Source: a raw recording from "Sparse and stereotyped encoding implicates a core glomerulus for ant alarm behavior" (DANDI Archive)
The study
The authors image odour-evoked calcium signals in the antennal lobe, the brain's first smell centre, of living ants. They ask how alarm pheromones are represented across its glomeruli and how alike this is between individuals. General odorants and a paraffin oil control were also given.

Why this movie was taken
It is one of many recordings, from the general odorant experiment; nobody chose it for what it shows, so it may be uneventful. A 60-day-old Ooceraea biroi worker expresses GCaMP6s (brighter when calcium rises) in olfactory sensory neurons, whose axons end in the glomeruli. Ethanol (48%) was given from 2.3 to 7.3 s. Right antennal lobe; up is lateral, right anterior in the record, but the picture may be rotated or mirrored. Left: fluorescence, dim planes brightened. Right: largest dF/F among the planes against the first two volumes, black 0% or less, white +150%; falls are not shown. Maximum projection of 8 of 33 planes, 35-140 µm deep, 15 µm apart, so depth is lost. 40 volumes, about 1.2 s apart, 0 to 47.18 s; 0.385 µm per pixel. Sideways shifts were corrected, but not depth drift or bleaching; movement can cause speckle, patches or bright edges at right.

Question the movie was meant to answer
Does calcium in the sensory axons change around the ethanol stimulus, and if so where, when and for how long?

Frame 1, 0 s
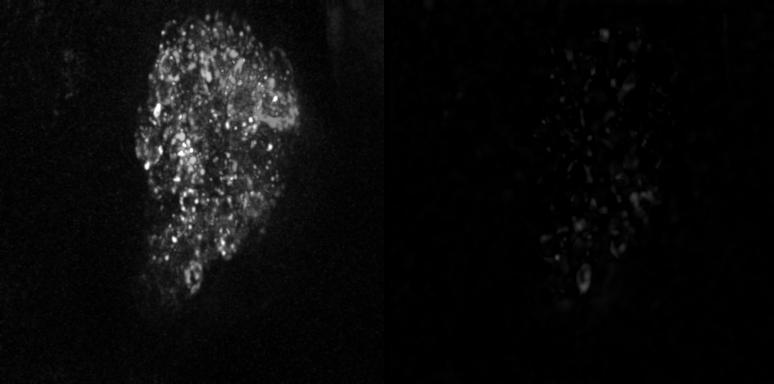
The right antennal lobe is at rest, about two seconds before ethanol reaches the antenna. Olfactory sensory neurons in the antenna send their axons here, where they end in glomeruli, knots of neuropil in which they synapse onto projection neurons and local interneurons. In insects generally, neurons expressing the same odorant receptor converge on the same glomerulus, and this ant has roughly 500 of them. When an odorant opens the receptor channels, spikes travel to the terminals and calcium enters through voltage-gated channels, so GCaMP6s here reports the sensory input to the lobe rather than its output.

The indicator's resting fluorescence already outlines the lobe. The axons and terminals appear as a dense mass of bright puncta, probably varicosities or axons seen end-on, with some ring-shaped profiles, such as one at the narrow end, that suggest terminals lining a glomerulus's rim. Bright spots need not be active, since expression and packing also set resting brightness.

The dF/F map holds only faint specks and a weak outline of that ring. This volume is part of its own baseline, so values near zero are expected, and the specks show small variation between volumes. Ethanol will test whether any glomeruli receive extra calcium-driving input, and for how long.

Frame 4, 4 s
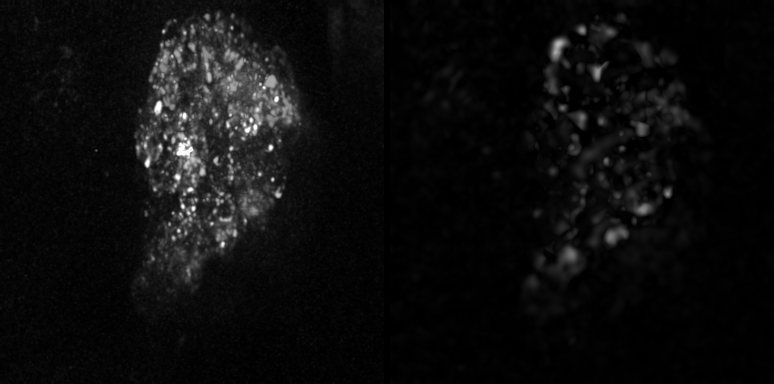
Ethanol has been on for about 1.3 s, and the sensory axons show no response that I can yet separate from movement of the brain. Increases are scattered over most of the lobe as spots, crescents and soft patches, and many change place between consecutive volumes. The ring-shaped profile at the narrow end blurs, sharpens and blurs again, as if the living tissue were shifting in depth through the imaged planes, perhaps from muscle contraction or haemolymph pulsation. That also better explains its faint outline in the first map, which I put down to small variation.

One candidate stands out: a glomerulus near the lobe's edge, toward the narrow end, showed a small C-shaped rise in the volume that began as ethanol came on. Most of that rise has already gone at 4 s, leaving a patch at one part of the rim. The site is brighter whenever the narrow-end ring is sharp and dimmer whenever it blurs, even in the two volumes before ethanol, so depth is the simpler explanation so far. A real response should stay in one glomerulus through the pulse, whatever the depth, then decay.

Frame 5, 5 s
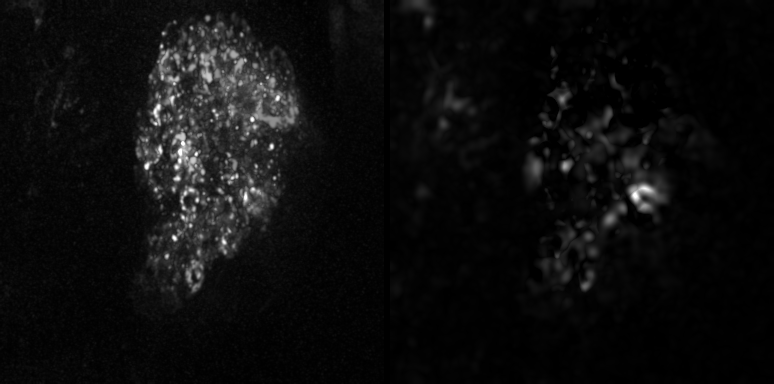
About 3 s into the ethanol pulse, sensory terminals brighten at two places on the lobe's edge. One is a soft, oval, glomerulus-sized patch on the edge opposite the earlier candidate, which had shown almost nothing up to 4 s and now reaches roughly +40%. Its dim terminals brighten in resting-type fluorescence too, beside a brighter glomerulus that keeps its shape, which is what calcium entering one set of terminals should look like if their receptor neurons are firing.

The other is the earlier candidate, partway toward the narrow end, where the weaker patch of 4 s becomes a strong C-shaped rise, near the top of the scale in places. Firing there is possible, with terminals around the glomerulus's rim, but movement competes strongly. The ring at the narrow end is sharp again, the same C appeared more faintly the last time it was sharp, and a fine branched process outside the lobe comes into view in this same volume, so the tissue has shifted in depth. Most spots across the broad end seen at 4 s have faded, so those were probably movement or brief fluctuations. Persistence through the pulse, then decay, would favour calcium.

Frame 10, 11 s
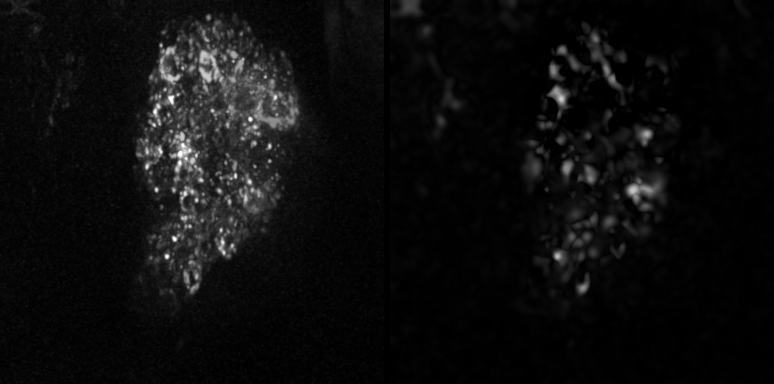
The sensory terminals of the opposite-edge glomerulus behave like an ethanol response: the patch holds one place and shape from 5 s, is strongest near the end of the pulse at about +50%, and falls to roughly half of that at 10-11 s. Its receptor neurons probably fired while ethanol was present and slowed soon after it ended at 7.3 s. The tail could reflect lingering odour, continued firing, calcium clearance and GCaMP6s's own slow decay, which this movie cannot separate.

The brighter candidate toward the narrow end is less clear. It stays strong past 8 s and is weaker, though well raised, at 11 s. The fine process outside the lobe stays visible over the same period and also dims by 11 s, so a sustained depth shift could hold this site bright, and its steadiness is not evidence for calcium. A patch beside it rises with it while its projected fluorescence stays at or below baseline, so it is probably movement as well. Rims and spots strengthening in the broad end at 10-11 s accompany rings coming into focus, which tissue shifting in depth also explains better.

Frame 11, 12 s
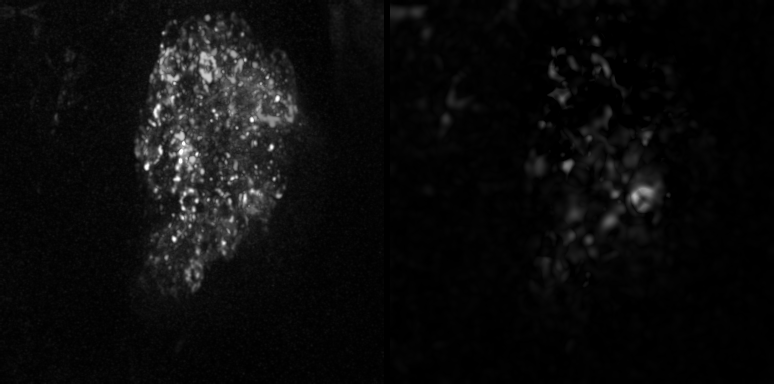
About 5 s after the ethanol pulse ended, the opposite-edge glomerulus has faded to a faint patch, well under half its strength near the end of the pulse, still in the same place. That is the course expected as its receptor neurons stop firing and calcium is cleared from their terminals.

The brighter candidate toward the narrow end does not follow that course. Its terminals are no dimmer than at 11 s and form a compact ring around a darker core. Meanwhile the rims and spots strengthened at 11 s in the broad end, and the rim at the narrow end, mostly fade together within one volume, as displaced tissue returning toward an earlier depth would. This site could have a slower response than its counterpart, since ethanol may persist at some receptors, but the fine process outside the lobe is also still brighter than at the start, so a sustained depth shift remains. The ring fits terminals concentrated around the glomerulus's rim, or simply its bright edge in focus. The weaker patch beside it also persists and carries the same doubt.

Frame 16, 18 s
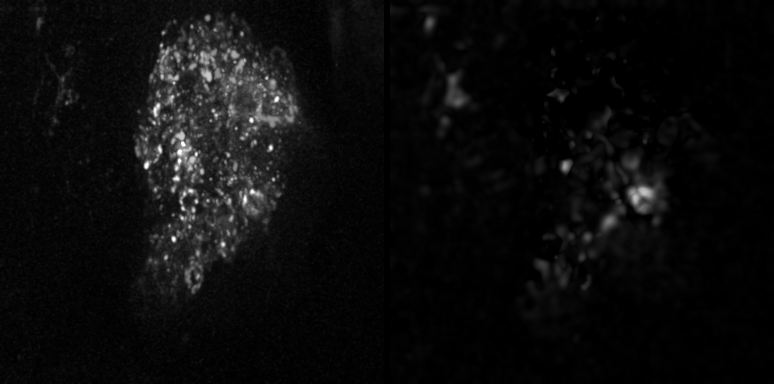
The candidate glomerulus toward the narrow end brightens again nearly 11 s after ethanol ended: its terminals weaken to about 13-15 s, then recover by 18 s to almost their level during the pulse, still brightest around much of the rim. GCaMP6s's own decay, typically a second or two, cannot account for a late recovery. Renewed firing could, but the fine branched process outside the lobe does the same, dimming to about 12 s and then sharpening to its earlier peak. The process also appeared together with this site at 5 s. Tissue drifting in depth therefore probably causes much of the rise here, including part of the onset, and the patch beside it dips and recovers in step.

The opposite-edge glomerulus breaks from that pattern. It keeps fading while the drift returns and is now almost at baseline. A patch that only reflected depth should have come back with the others, so its rise around the pulse is the better evidence that ethanol drove calcium into sensory terminals.

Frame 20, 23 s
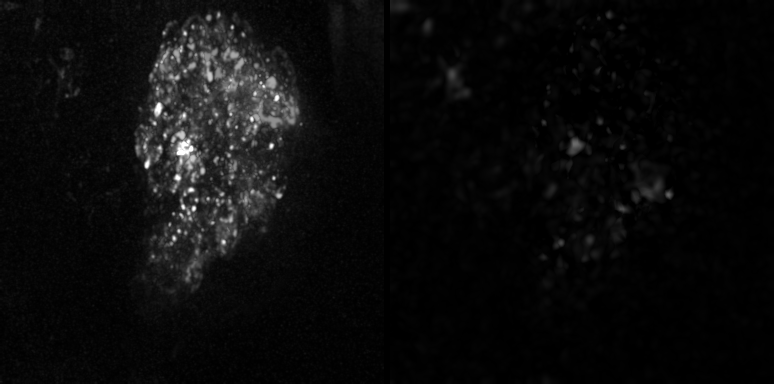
The candidate glomerulus toward the narrow end loses most of its apparent rise, but not in the smooth way expected from calcium clearing. Its sensory terminals dim sharply by 19 s, stay lower at 21 s, partly recover at 22 s and fall to a faint, diffuse patch at 23 s. The neighbouring patch and spots toward the narrow end weaken, return and weaken again in the same volumes, so a shared depth movement probably drives much of this fluctuation. By 23 s the narrow-end ring is blurred and the fine process outside the lobe has dimmed, which suggests another shift in depth. The duration of any ethanol response at this site therefore remains uncertain. The opposite-edge glomerulus stays close to baseline throughout, as expected if its response is over.

A small cluster near the lobe's middle brightens gradually from 21 s. Starting some 14 s after ethanol ended, this more likely reflects bright terminals drifting into view than an odour response, although spontaneous firing is possible.

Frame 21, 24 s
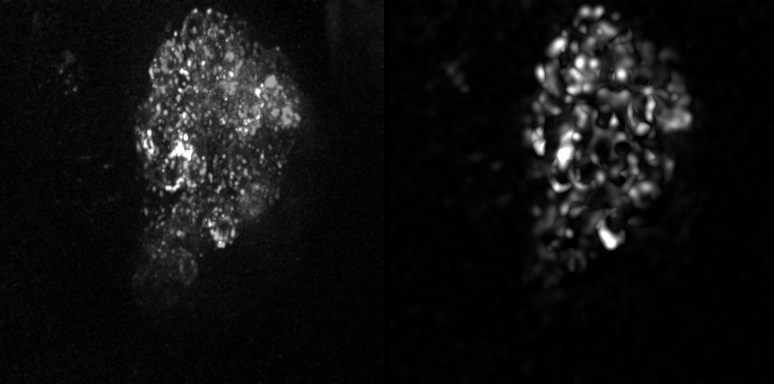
The whole antennal lobe appears to move abruptly, probably because a muscle contraction or a surge of haemolymph shifts the living brain, mainly in depth. Apparent rises break out across nearly all of it within one volume, about 17 s after ethanol ended. If receptor neurons had fired together, their terminals should have brightened in place. Instead, the pattern of terminals is rearranged in resting-type fluorescence: some bright spots present at 23 s vanish, a beaded ring appears at the lobe's edge near the narrow end, and the narrow end dims. The map's crescents and dark gaps fit displaced glomerular rims, especially since falls are hidden.

The strongest rise near the narrow end coincides with that new ring, so it probably isn't the neighbouring patch responding again. The mid-lobe cluster also stretches and brightens, consistent with bright terminals moving into view. The candidate glomerulus cannot be followed reliably here. Some calcium change could be hidden underneath, but this volume offers no evidence of a second odour response.

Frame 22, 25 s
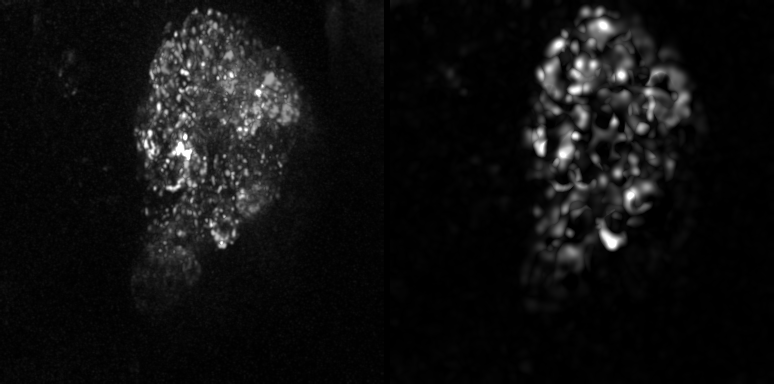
The antennal lobe stays displaced rather than springing back: most spots and crescents from 24 s keep their places, and the beaded ring near the narrow end is still in view. The brain seems to have settled at a new depth, with smaller adjustments continuing. The large rounded profile at the narrow end remains, the mid-lobe cluster shrinks and dims, and the fine process outside the lobe stays out of view.

Against this background, a glomerulus at the lobe's edge, at or very near the candidate site toward the narrow end, strengthens from a soft patch into a C-shaped rise around a darker core, and its terminals brighten modestly in resting-type fluorescence. Calcium could be rising there through spontaneous firing, but about 18 s after ethanol ended and just after a large movement, a bright rim shifting into view is more likely. If this is the same glomerulus, movement alone can draw the C shape seen during the pulse, so that shape says little about an odour response.

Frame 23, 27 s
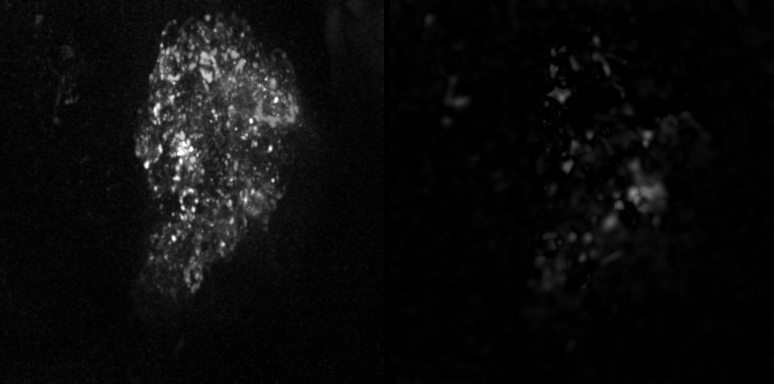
The antennal lobe moves back toward its starting depth within one volume, ending the displacement, so I was wrong at 25 s that the brain had settled at a new one. The small ring at the narrow end is sharp again, the beaded ring is gone, and almost all the apparent rises vanish together. Calcium clearing and GCaMP6s decay would not normally switch off the whole lobe this fast while restoring its earlier pattern of terminals, so this confirms that movement dominated at 24-25 s.

With that removed, the candidate glomerulus is the clearest remaining rise. Its C shape has become a soft, moderate patch, with a weaker spot toward the narrow end. Some calcium could still be raised in these terminals, about 19 s after ethanol ended. However, the fine process outside the lobe has reappeared with its own apparent rise, as at 18 s, so the return is probably incomplete and slow drift could also explain the patch.

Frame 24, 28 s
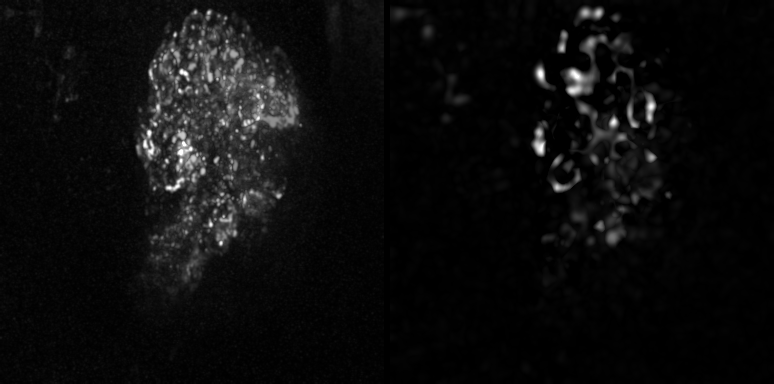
The antennal lobe shifts again within one volume, so the return I described at 27 s was only a pause between movements. The brain is probably being pushed by repeated muscle contractions or haemolymph surges. Sensory terminals are rearranged in resting-type fluorescence: the sharp ring at the narrow end blurs, a small mid-lobe ring is lost, and a bright arc appears nearby. The apparent rises concentrate in the broad end and middle as crescents, paired rims and a web around dark gaps, which fits displaced glomerular borders better than many receptor types firing together about 21 s after ethanol ended. The narrow end stays fairly quiet this time, so the lobe may have moved or tilted differently than at 24 s.

The candidate glomerulus drops from a soft, moderate patch to a faint mesh. Because this coincides with the shift, it cannot be timed as calcium clearing, and it suggests that at least part of the 27 s patch depended on depth.

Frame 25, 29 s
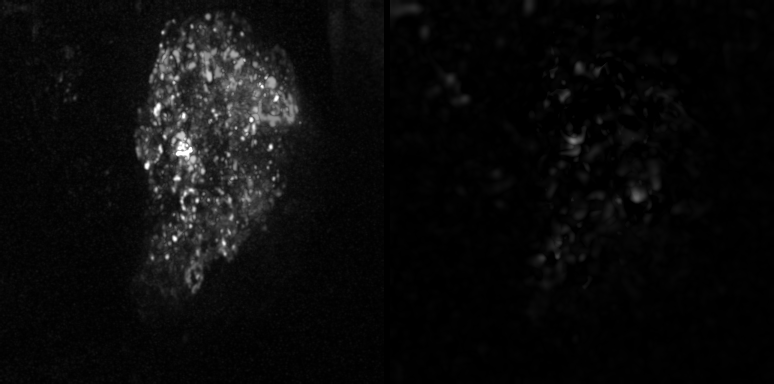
The antennal lobe returns close to its starting depth within one volume, so the 28 s shift was as brief as a single volume. The ring at the narrow end and the small mid-lobe ring are sharp again in resting-type fluorescence, and the crescents, paired rims and web vanish together, which a tissue shift explains better than calcium clearing across many glomeruli at once. With the tissue nearly realigned, most sensory terminals show little rise above baseline, so there is no sign of a widespread ethanol response persisting about 22 s after the pulse.

The candidate glomerulus goes from a faint mesh to a small, moderate spot with a dim halo. Its reappearance on realignment supports the view that the 28 s drop was mostly movement. Some calcium may linger there, but the fine process outside the lobe keeps its own apparent rise, so slow drift remains just as plausible. The stacked arcs at the bright mid-lobe cluster probably mark small leftover displacement of bright terminals rather than firing.

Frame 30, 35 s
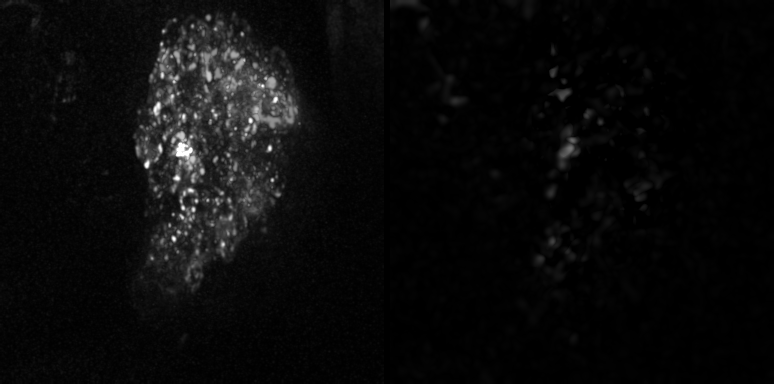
The antennal lobe keeps shifting, and the candidate glomerulus rises and falls with it before nearly returning to baseline. At 30 s, about 23 s after ethanol ended, its terminals brighten into a C shape. The rise breaks up at 31 s, becomes a displaced arc at 33 s, shrinks by 34 s as spots scatter across the lobe, and is a faint mesh at 35 s. Spontaneous firing is possible, but a moving bright rim better explains the changing shape, especially as the fine process outside the lobe fades at 30 s and returns by 35 s.

That process again shows an apparent rise at 35 s while the candidate is nearly dark, so it was a poorer guide to drift at this glomerulus than I implied at 29 s. The candidate's decline across 27, 29 and 35 s, when the process is visible, could include calcium clearing. However, the narrow-end ring is softer now, so the depths do not match exactly. The mid-lobe cluster, now the clearest rise, probably reflects displaced bright terminals.

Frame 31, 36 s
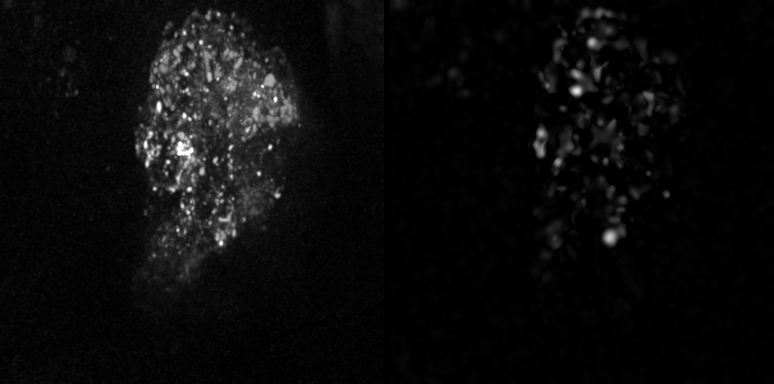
The antennal lobe jumps again within one volume, about 29 s after ethanol ended, and the displacement resembles the one at 28 s. In resting-type fluorescence the narrow-end ring blurs, the small mid-lobe ring disappears and a beaded arc replaces it. The brain may therefore be returning to a similar displaced position, as repeated muscle contractions or haemolymph surges could produce.

Apparent rises break out as spots, paired blobs and concave-sided patches across the broad end and middle. Their timing with the rearranged terminals favours passing glomerular rims over many receptor types firing together. The strongest spot near the narrow end lies at newly prominent bright terminals along the lobe's edge, so movement could explain it without a delayed response.

The mid-lobe cluster stays bright in fluorescence but loses most of its apparent rise, consistent with a small displacement of bright terminals. The candidate glomerulus shows no clear rise, but this displaced volume cannot show whether its calcium has cleared.

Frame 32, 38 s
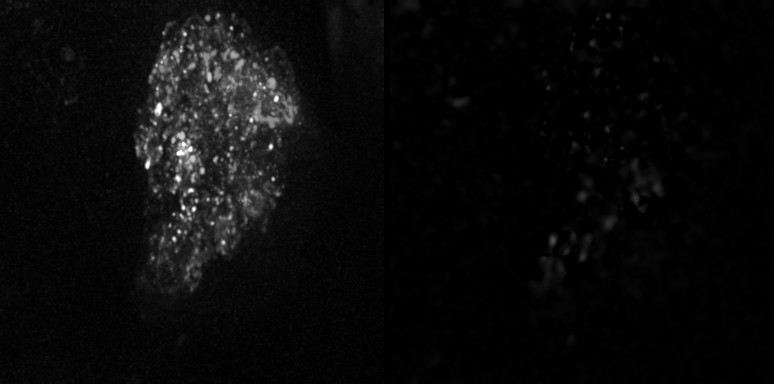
The antennal lobe returns close to its starting depth within one volume, so the 36 s displacement was another brief excursion, probably driven by muscle contraction or a haemolymph surge. The small mid-lobe ring and the terminals of the narrow end reappear in resting-type fluorescence, while the strong spots and patches across the broad end and middle nearly all vanish. The bright spot at the lobe's edge near the narrow end goes with them, which supports displaced terminals rather than a delayed response.

With the tissue nearly realigned, most sensory terminals sit near baseline about 31 s after ethanol ended. At or close to the candidate site, a faint, broken mesh remains, far weaker than during the pulse. Any calcium response there has therefore probably largely subsided, though repeated movement hides when. The faint remainder need not be calcium: weak patches also persist at the narrow end, and the fine process outside the lobe is back with its own apparent rise, so the realignment is probably incomplete.

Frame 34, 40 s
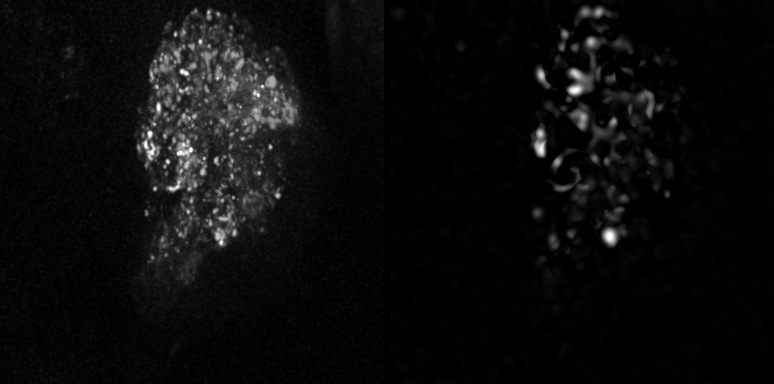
The antennal lobe first comes to near rest at 39 s, then jumps again within one volume at 40 s, about 33 s after ethanol ended. At 39 s the narrow end and small mid-lobe ring are still in view, and the faint mesh at the candidate glomerulus has gone, along with the apparent rise of the fine process outside the lobe. Any response in those terminals has therefore probably ended, and the 38 s remainder was more likely residual displacement, though bleaching could hide a small calcium rise.

The jump resembles those at 28 and 36 s: the narrow end blurs and a beaded arc replaces the mid-lobe ring, with a matching curl in the map. Rims and paired blobs spread across the broad end and middle, and the bright spot at the edge near the narrow end returns with its bright terminals. This recurrence favours repeated movement, perhaps from muscle contraction, over widespread firing, although the movement could mask smaller calcium changes.

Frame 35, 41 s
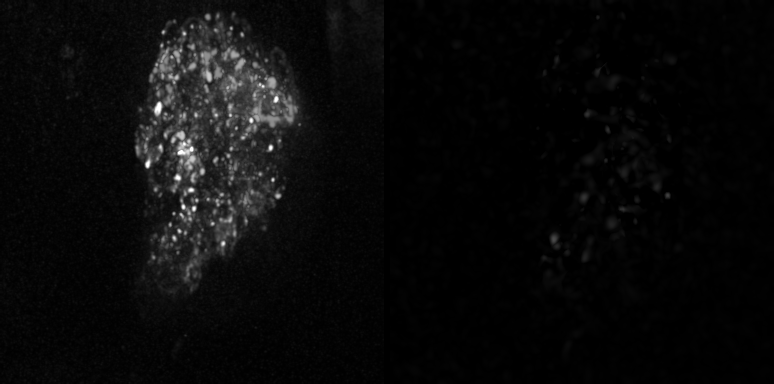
The antennal lobe drops back close to its starting depth within one volume, so the 40 s jump was another brief excursion. Sensory terminals in the narrow end and the column of bright puncta through mid-lobe reappear in resting-type fluorescence, while the beaded arc, its curl in the map and nearly all the rims and paired blobs disappear together. Calcium clearing from many glomeruli would not also restore the old pattern of terminals. Excursions near 24-25, 28, 36 and 40 s are unevenly spaced, which probably fits occasional muscle contractions better than a steady heartbeat, although one volume every 1.2 s would sample a fast beat poorly.

About 34 s after ethanol ended, no glomerulus-sized rise stands out along the lobe's edge, including the candidate site. This agrees with 39 s that any response there has probably ended. The remaining weak patches and small spots, mainly in the middle and narrow end, are probably incomplete realignment, though slight calcium fluctuations are possible.

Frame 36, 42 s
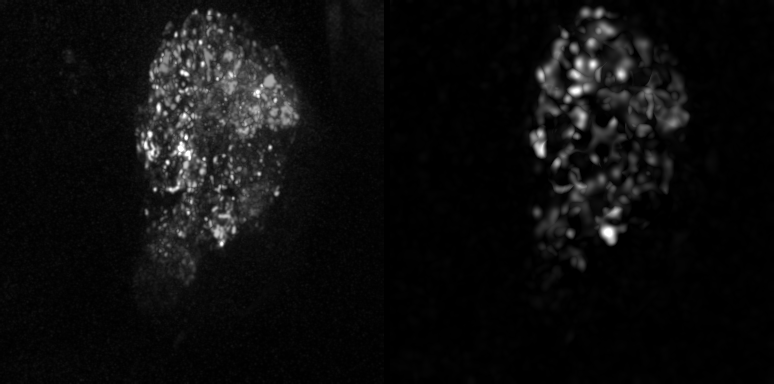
The antennal lobe jumps again within one volume, about 35 s after ethanol ended and only two volumes after the 40 s excursion. The sensory terminals are rearranged as before: the narrow end blurs and dims, the beaded arc returns in mid-lobe with its curl in the map, and the bright terminals at the edge near the narrow end reappear with the strongest apparent rise. The pattern is closest to those at 24-25 and 40 s. Repeated firing in the same glomeruli could also give a recurring map, but it would not make other terminals disappear from view, so a return to a similar displaced depth explains more.

The excursions have started about 4, 9, 4 and then 2 s apart, so their spacing is irregular and shows no steady trend, which fits occasional muscle contractions. Paired spots, blobs and concave-sided patches across the broad end and middle fit displaced glomerular rims. They give no evidence of a late ethanol response, but could hide small calcium changes, including at the candidate glomerulus.

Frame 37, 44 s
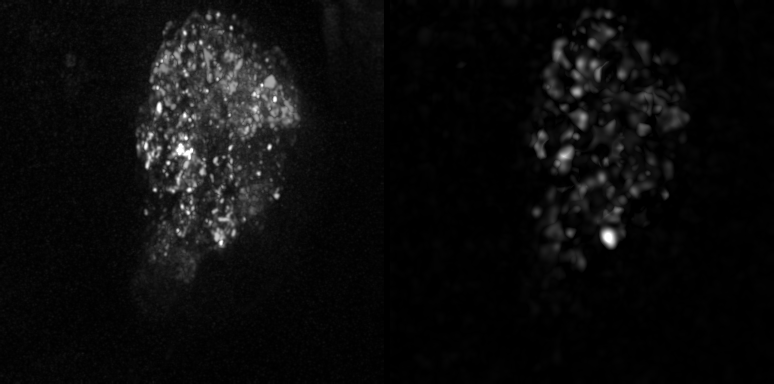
The antennal lobe is only partway back from the 42 s jump, about 36 s after ethanol ended, unlike the excursions at 28, 36 and 40 s, which reversed within one volume. Many spots and concave-sided patches across the broad end and middle keep their places but weaken. The beaded arc of sensory terminals breaks up and its curl leaves the map, while the narrow end stays blurred. The brain has probably stopped at an intermediate depth, perhaps because a muscle contraction is relaxing slowly or another has followed. Weakening in place could also be calcium clearing, but the simultaneous rearrangement of terminals favours movement.

The spot at the edge near the narrow end remains the strongest rise and becomes more compact. Its earlier appearances in displaced volumes suggest bright terminals held in view, although local firing is possible. A new rise at the mid-lobe cluster likewise probably marks displaced terminals. Neither suggests a late ethanol response, and the candidate glomerulus cannot be judged at this depth.

